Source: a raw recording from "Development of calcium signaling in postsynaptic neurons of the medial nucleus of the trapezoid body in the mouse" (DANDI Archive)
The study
The authors image calcium in MNTB neurons, glycinergic auditory brainstem relay cells each driven by a giant glutamatergic synapse (calyx of Held), in slices from mice aged one day to three weeks, spanning hearing onset (about day 12), while giving transmitter receptor agonists or trains of electrical stimuli.

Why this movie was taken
It is one of many recordings collected to compare calcium signalling across ages; it was not selected for its content and may be uneventful. Male GlyT2Cre-GCaMP6f mouse, postnatal day 21, brainstem slice, electrical stimulation at 100 Hz; the same session also holds 50 and 10 Hz recordings. Widefield GCaMP fluorescence (480 nm excitation; brighter when calcium rises). Left: fluorescence at fixed contrast, not corrected for bleaching. Right: dF/F against a running 40 s median after removing a linear trend (dark grey none, black -1.6%, white +4.9%); slow or sustained changes are suppressed. Paired light and dark edges there suggest movement; horizontal bands or uniform shifts may be optical. No motion correction. Every second raw frame of 31-223 (of 240), about 2 s apart, 0 to 192.2 s; 4x4 binning. Stimulus times and scale are not recorded; orientation may be altered.

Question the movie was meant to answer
Does calcium in MNTB neurons change during 100 Hz electrical stimulation at this age, and if so in which cells, when and for how long?

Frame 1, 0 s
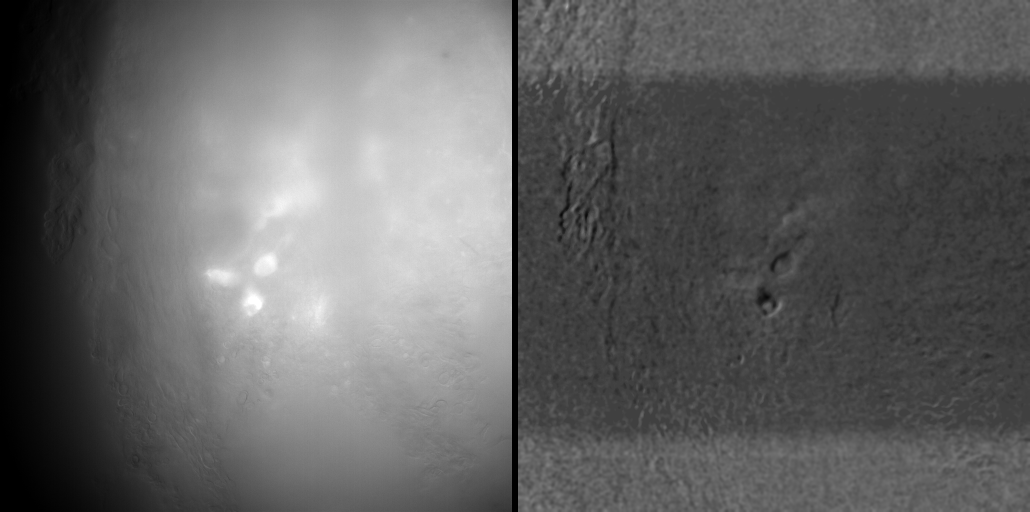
The MNTB relays sound-driven spikes as inhibition: each glycinergic principal neuron receives one calyx of Held, whose glutamate opens AMPA and NMDA receptors on the cell body, and the neuron passes glycine on to other auditory brainstem nuclei. GCaMP6f, expressed through GlyT2-Cre, reports calcium in these postsynaptic cells rather than in the glutamatergic calyx. Calcium can enter through NMDA receptors and voltage-gated channels during spiking, then be buffered and pumped out. By P21, well after hearing onset, other work describes brief synaptic currents and fewer NMDA receptors, so the 100 Hz train tests whether a mature neuron still accumulates calcium when driven fast.

Three compact, bright profiles, probably neuronal somata, sit close together beside a blurrier elongated patch that may be dendrite or an out-of-focus cell. Their steady brightness could mean strong expression, raised resting calcium or poor health; one frame cannot separate these. The surrounding haze is probably out-of-focus neuropil and deeper cells. No soma shows a convincing calcium rise: two have paired light and dark rims, as does unlabelled-looking tissue near the slice's dim side, so the tissue has shifted slightly relative to its median position, and the horizontal bands are probably optical. Whether stimulation has begun is unknown.

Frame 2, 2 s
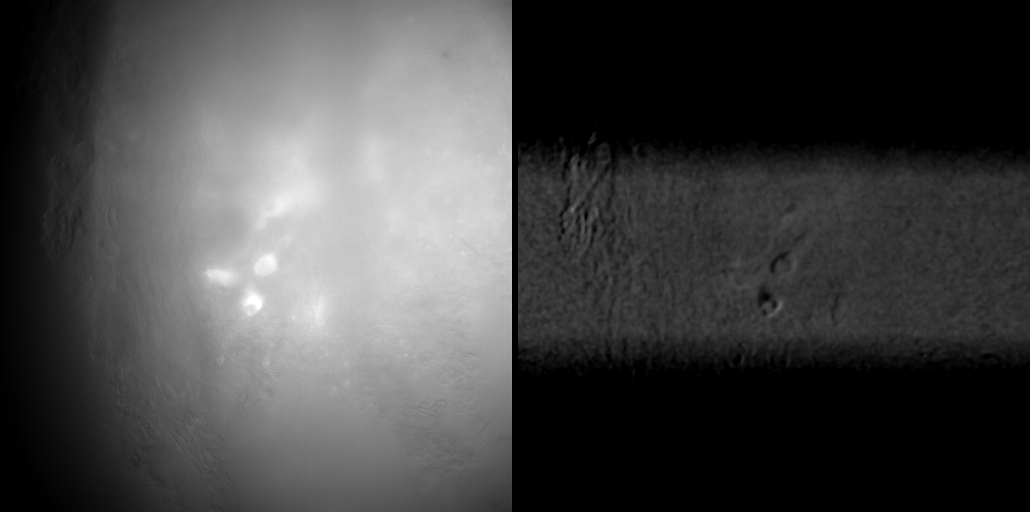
The neurons show no calcium response over these two seconds. The three bright somata and the elongated patch beside them keep the same brightness relative to one another, and the two rimmed somata carry the same dark edge on one flank and, more clearly in the lower cell, a light edge on the other. A calcium rise should lift GCaMP6f across the whole cell body, so these persistent rims fit tissue still sitting slightly off its median position.

The large dimming above and below the central strip crosses cells and cell-poor tissue alike with straight edges, so it is probably uneven illumination or readout, not a fall in calcium, and it would hide small responses there.

Either the train has not started, or the calyces are not driving these cells enough to build up calcium. A brief transient could also have been missed: GCaMP6f typically decays within about a second, and these frames are 2 s apart.

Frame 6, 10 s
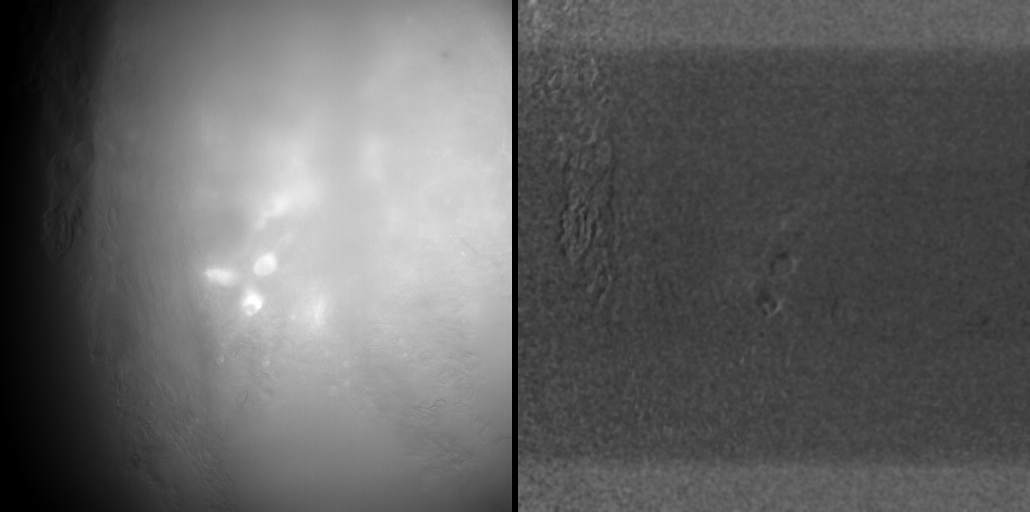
The MNTB neurons still show no calcium rise over these eight seconds: none of the three bright somata, nor the elongated patch beside them, lifts as a whole cell body above its surroundings. The dark and light rims on two somata weaken gradually, most clearly by 8 to 10 s, and the textured tissue near the slice edge fades with them. The neurons are not clearing calcium, because the somata keep their brightness relative to nearby tissue. They are creeping toward the slice edge at a slow, fairly steady pace, by about 2% of a soma's width here, and are passing through the position that the running median represents. Slow mechanical relaxation of the slice or bath flow could carry them.

The straight-edged dimming retreats outward and by 10 s has reversed to slight brightening at both margins, which supports the earlier optical or readout explanation. With that dimming gone, no cell-shaped response emerges in the newly readable tissue either.

The neurons are therefore either unstimulated so far, not recruited by the electrode, or handling any calcium entry below what this view can detect; a sustained plateau could be partly filtered out.

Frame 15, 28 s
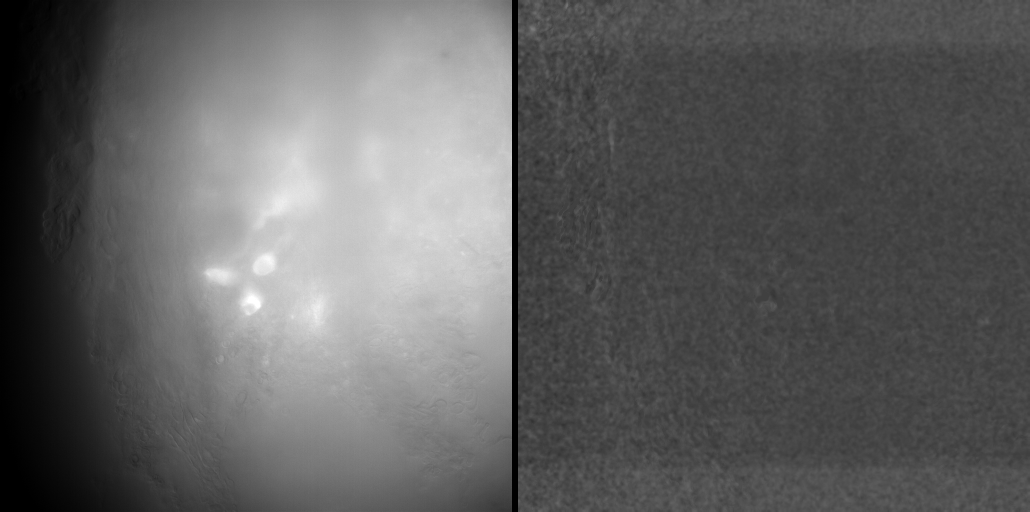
The MNTB neurons stay quiet through this interval: none of the three bright somata brightens as a whole cell body, and from 20 to 24 s they are nearly indistinguishable from their surroundings in dF/F. That leaves no sign of calcium accumulating faster than the cells can buffer and extrude it, although a sub-second GCaMP6f transient between frames, or a slow plateau, could still escape.

The soma rims persist at 12 s and have almost gone by 16 s, yet the textured tissue at the slice edge is still strongly mottled then, calming only by 20 s. The somata continue to creep toward the slice edge, while the loose edge tissue moves mostly along the edge instead, so it probably moves partly independently of the nucleus.

At 28 s the lower soma shows a faint light patch beside a darker spot. It is small, uneven and seen once, so slight movement explains it at least as well as calcium entry. The deep dimming at 12 s spares only a straight-edged central strip, again optical, and hides any response outside it.

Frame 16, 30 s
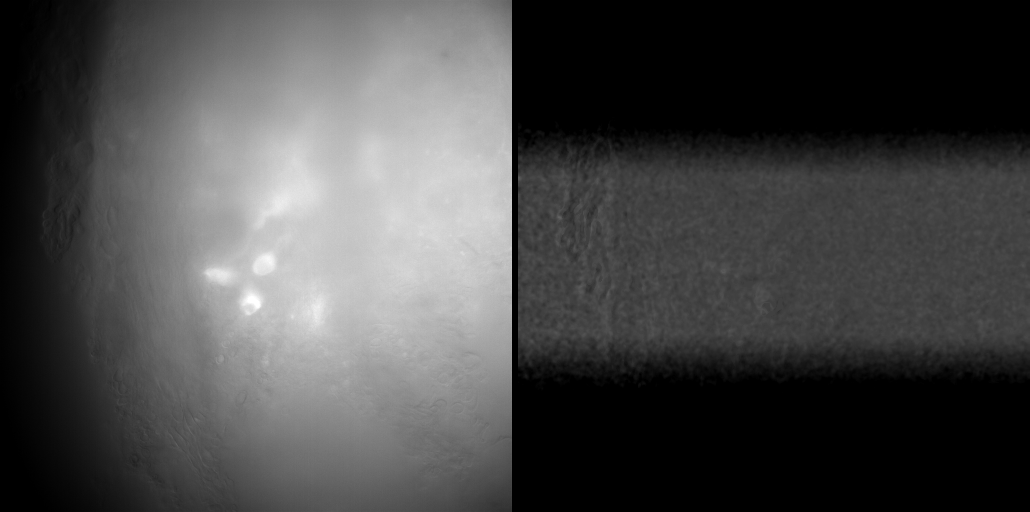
The MNTB neurons still show no calcium response. At the lower soma, the faint light patch seen at 28 s has not grown into a cell-wide rise. Instead its pattern has rearranged: the upper flank, dark two seconds ago, is now slightly light, and a thin light and dark arc crosses the cell body. Calcium entering through NMDA receptors or voltage-gated channels during a train should lift GCaMP6f with one polarity across the cytoplasm, so this reversal strengthens the movement explanation. The soma nearest the slice edge shows only weak, uneven flecks, and the third barely differs from its surroundings.

The lower cell's bright rim around a small dark spot may be cytoplasmic GCaMP6f excluded from the nucleus, often a sign of a healthier cell, though one focal plane cannot settle this.

The straight-edged dimming has returned, probably optical as before; it leaves the three somata readable but hides responses in any cells above and below the strip.

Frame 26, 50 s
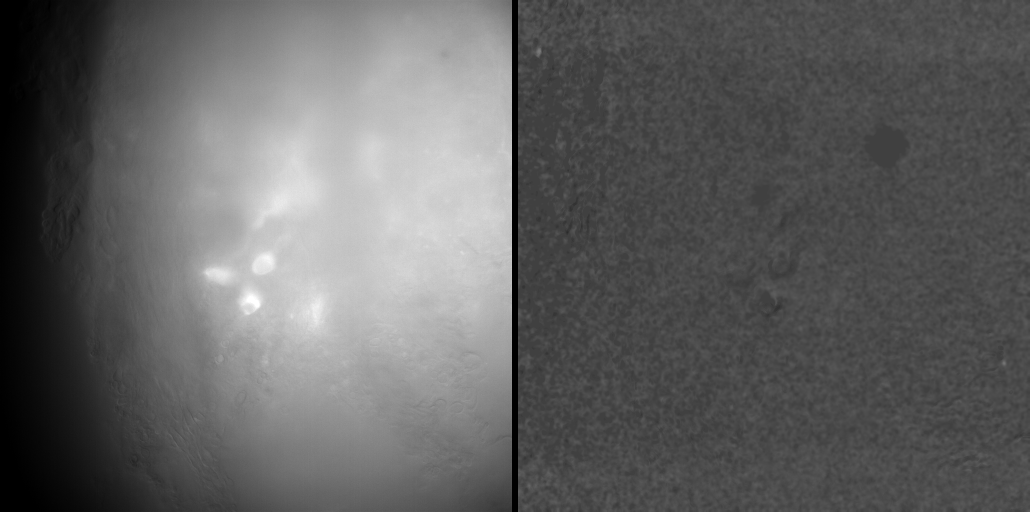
The three MNTB somata show no sign of accumulating calcium over these twenty seconds. From 34 to 50 s the deep dimming is absent from the frames examined, so tissue above and below the three bright somata is readable too. The hazy patch beyond them brightens by roughly half a percent, which a slow change of focus could do.

By 44 to 46 s the soma nearest the slice edge and patches around the other two look slightly darker. Edge tissue is mottled again at 46 s, and at 50 s the upper and lower somata carry curved light and dark rims. A small shift or focus change explains this better than calcium falling in all three cells, especially as no rise preceded it, though a small fall cannot be excluded.

The smooth patch that stands out at 50 s, away from the somata, lies over a faint, blurred bright spot, probably a deeper neuron. Relative to its surroundings the spot was steady until about 46 s and has brightened by about 0.3% by 50 s. The patch's noise-free zero is expected where brightness changes steadily in one direction, so that each frame equals its own running median. Calcium beginning to build up in that cell is possible, but so is slow movement into focus.

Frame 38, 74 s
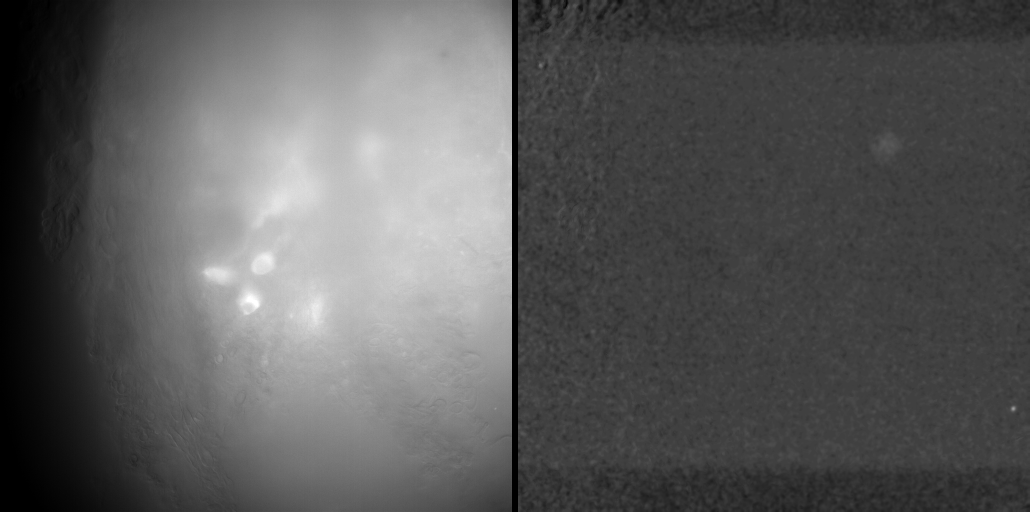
A blurred, probably deeper neuron away from the bright somata brightens slowly through this interval, the first cell-like rise with no dark counterpart. Relative to nearby tissue its spot gains about 1.2% between 52 and 74 s, evenly and in one direction, and the gain is strongest at its centre and fades smoothly outward. Its dark look up to 66 s and light look at 70 and 74 s in dF/F are the two halves of this one ramp, seen against a median that spans both sides of each frame. The sharpness of the other somata hardly changes, so a focus shift of the whole slice is unlikely. Calcium accumulating in this cell over some twenty seconds is therefore plausible, although a slow local movement toward focus could look similar.

The three bright somata and the elongated patch show no calcium rise. Thin rims and slightly dark patches persist on them through 66 s, then largely vanish by 74 s, as continued small creep would produce. At 70 s the central tissue darkens together while the margins brighten, and by 74 s the margins have turned dark, an optical pattern rather than a network response.

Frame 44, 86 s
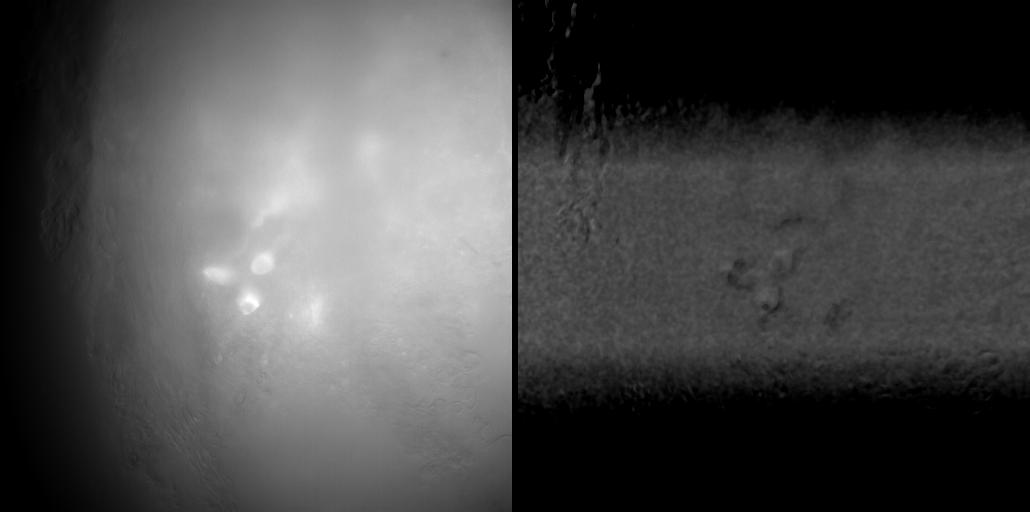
The MNTB somata still give no convincing calcium rise, and the rims that build up on them in dF/F are not matched by a change in the cells. At 76 s the lower soma carries a small light spot against a dark one, but this is gone by 78 s. From 80 s dark crescents appear on the soma nearest the slice edge and on the lower soma, then strengthen to 86 s, when pale areas lie against them on the lower and upper cells. In the fluorescence, however, the cells keep the same brightness relative to nearby tissue and the same sharpness, and only creep toward the slice edge by about 2% of a soma's width. The median used for comparison reaches about 20 s either side of each frame, so growing rims need not mean that anything is happening at that moment. A 100 Hz train should lift whole cell bodies.

The blurred, deeper spot away from these cells levels off: it stays nearly 2% above its brightness at 38 s, wherever the optical dimming of the margins does not reach it. The plateau could be raised calcium that is not being cleared, or a cell that has settled in better focus.

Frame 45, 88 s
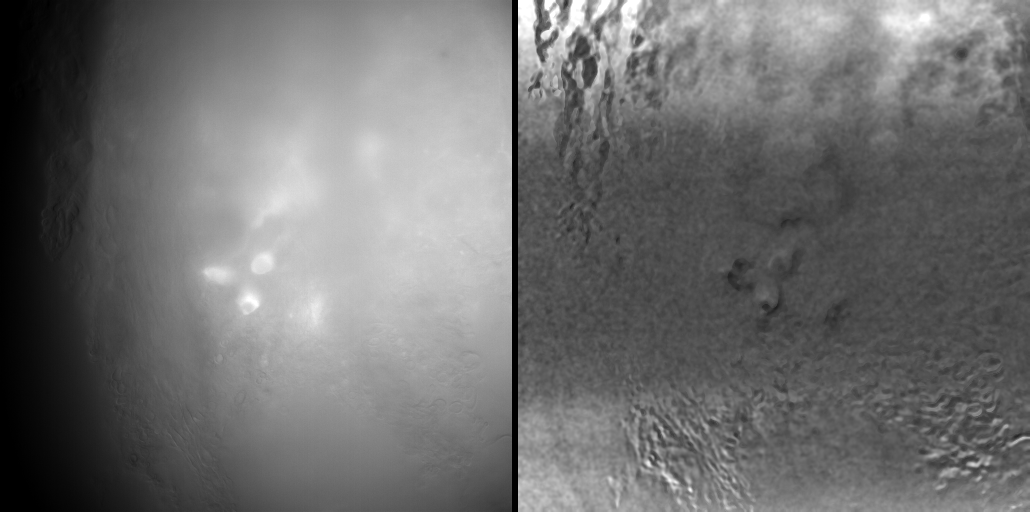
The three MNTB neurons still show no calcium response. In the fluorescence they are unchanged from 86 s in brightness and sharpness, and the dark crescents on the soma nearest the slice edge, and the pale centre, dark spot and dark flank of the lower soma, are almost the same in dF/F. A new bout of firing should have lifted GCaMP6f across these cell bodies. The persistent rims reflect a small offset from the running median rather than a displacement happening now. Steady calcium entry behind the lower cell's pale centre cannot be fully excluded, but its overall brightness gives no support.

The large brightening in the margins is a recovery: after the deep dimming they return to the brightness they had at 82 s, and look light only against a low median. It spans cells and cell-poor tissue in bands, so it is optical rather than recruited neurons. The cloudy light patches in the far band lack clear soma outlines; blurred deeper cells could contribute, but nothing there separates a calcium rise from the band itself.

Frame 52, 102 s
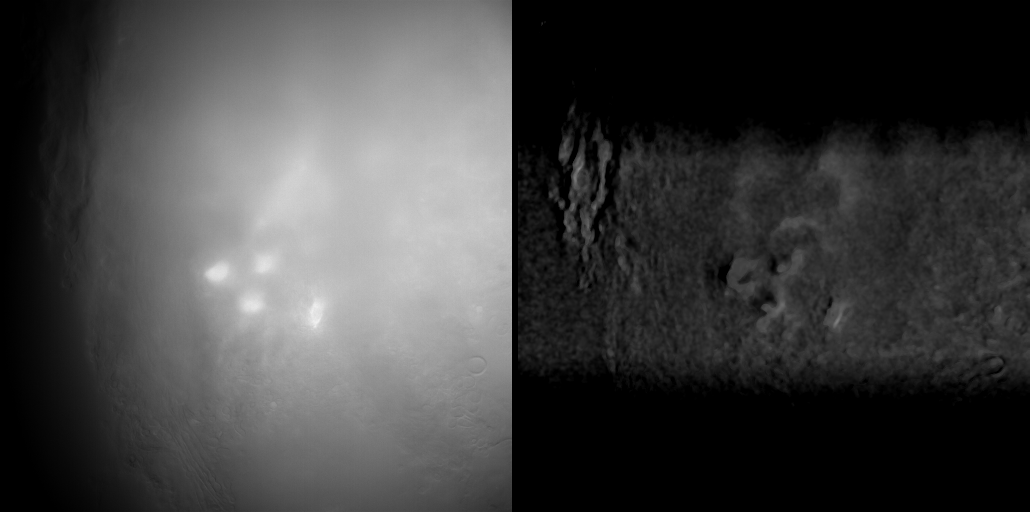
The MNTB neurons change focal plane, probably at about the time of the 100 Hz train. Between 92 and 98 s the lower soma loses its bright rim and dark centre, the upper soma and the elongated patch blur, the soma nearest the slice edge becomes more compact and brighter, and the hazy patch beyond them sharpens into a bright, streaked profile, probably a cell or process at a different depth. The somata also jump about 7% of a soma's width away from the slice edge. Calcium entry could brighten cells but not sharpen one while its neighbours blur. Likewise, losing the lower cell's dark centre this abruptly need not mean GCaMP6f has entered its nucleus.

Stimulus times are not stored, but in three 100 Hz recordings of the same length from P14 mice in this dataset, many cells brighten by several percent between 92 and 96 s, together with a jump of the tissue, and most of that rise fades within seconds. The timing match suggests that the train, or something delivered with it, moved this slice too. Here nearby tissue dims slightly instead of rising, and from 98 to 102 s the new pattern holds, without the decay expected of a brief response. A rise of a percent or so within these cells could still be hidden by the refocusing. The margins' collapse at 102 s is again optical.

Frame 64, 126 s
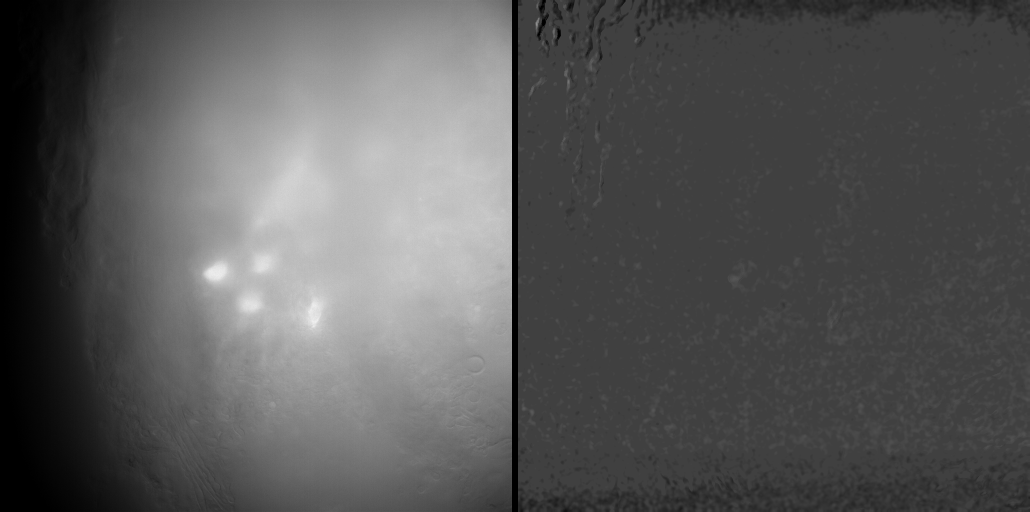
The soma nearest the slice edge brightens slowly across its whole body, the clearest cell-wide rise in a bright neuron so far. From 104 to 126 s it gains about 2.5% relative to nearby tissue, more at its centre, with no dark counterpart, while the upper and lower somata and the streaked profile stay within about 0.4%. Calcium building up in this one cell after the disturbance is possible. It sharpens slightly as it brightens, so movement toward focus could contribute, although its neighbours' sharpness hardly changes. A rise that takes some twenty seconds and begins about ten seconds after the sudden shift does not look like a normal response to a train.

In dF/F this appears only as a smooth soma-sized patch at 110 to 114 s, because a steady one-way change makes each frame its own median; from 118 s much of the field is noise-free for the same reason, and only a faint speckle remains on that soma at 126 s.

The other cells keep the appearance they took on after the focus shift. Their rims weaken through 110 and 114 s and vanish by 118 s, when the 40 s median should contain only the new position, so this is not calcium clearing. All the cells, with the surface tissue, creep back a little toward the slice edge.

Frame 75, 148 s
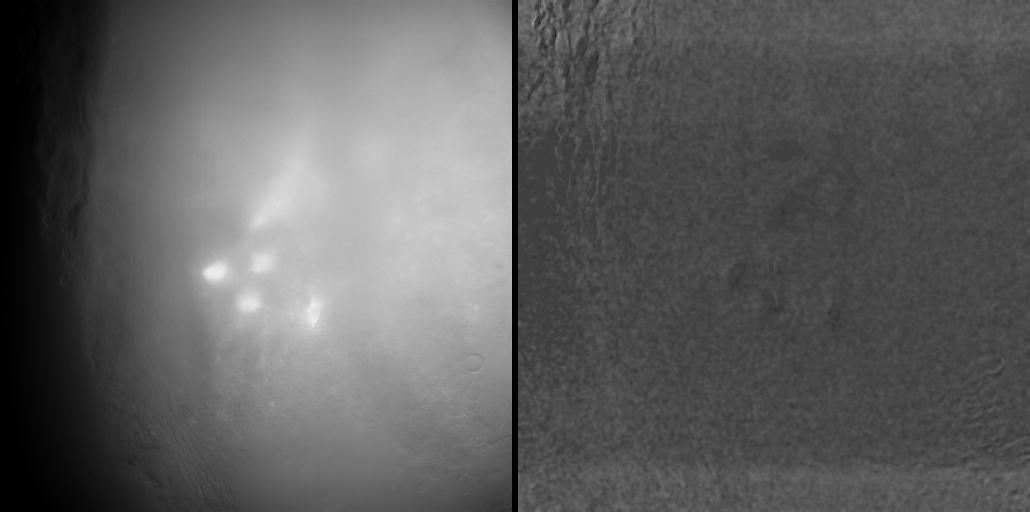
The elongated profile now brightens, the largest slow rise of the movie so far. Relative to nearby tissue its end nearest the somata gains about 3.5% from 124 to 144 s, then holds to 148 s. The gain is broad, strongest along the profile and without a dark counterpart, so movement across the field cannot explain it. Calcium accumulating in a dendrite or deeper neuron is possible. However, the profile also becomes much more sharply defined, and the upper and lower somata gain about half a percent, so focus drift remains a strong alternative. Because the change is slow and one-way, dF/F shows almost none of it.

The soma nearest the slice edge rises a little further to about 140 s and then levels off, without decaying. Its small light patch in dF/F at 134 to 140 s is the end of that ramp. By 148 s its flank facing away from the slice edge turns dark, and the lower soma and the streaked profile gain dark flanks on the same side. All the cells, and the ring-shaped surface feature, are still creeping toward the slice edge, which explains these flanks.

Neither rise has the rapid onset and decay expected of calcium driven by a train; slow calcium loading or refocusing fits better.

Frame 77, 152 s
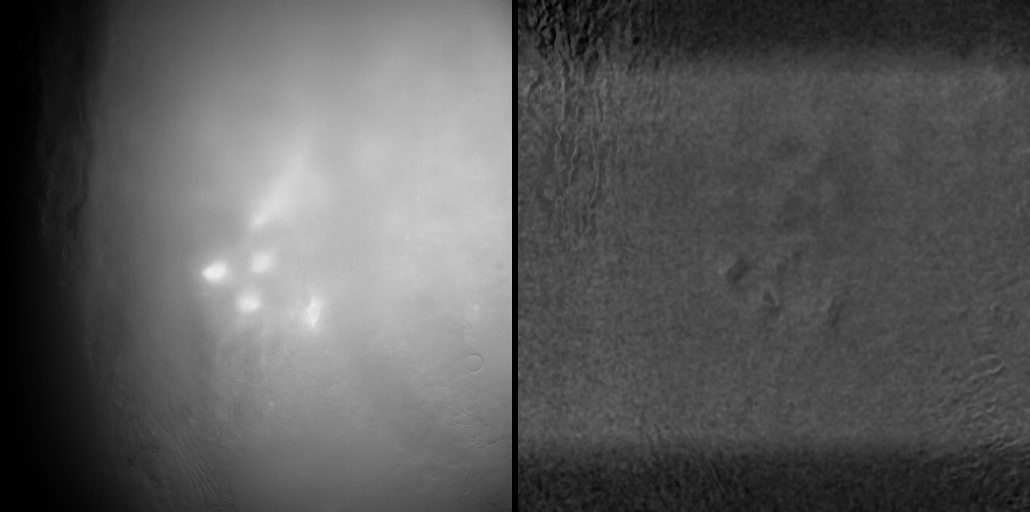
The MNTB neurons show no new calcium rise, and the darkening on their cell bodies probably reflects continued drift rather than calcium clearance. In the soma nearest the slice edge, the dark area broadens across much of the cell by 150 s. By 152 s it has resolved into a dark flank facing away from the edge, with a faint light rim on the opposite side. Its overall brightness relative to nearby tissue does not fall, so the cell keeps the level it reached earlier. The lower soma and the streaked profile keep dark flanks on the same side as before, as expected if the cells are still creeping toward the edge.

The smooth dark patches on the elongated profile and beside the lower soma stay near zero change while the central field lightens slightly, so they do not show calcium leaving those cells; the elongated profile in fact stays at its raised brightness.

The margins' collapse at 150 s and partial recovery by 152 s are again optical, and hide cells there. The readable central neurons show no sign of being driven by a train.

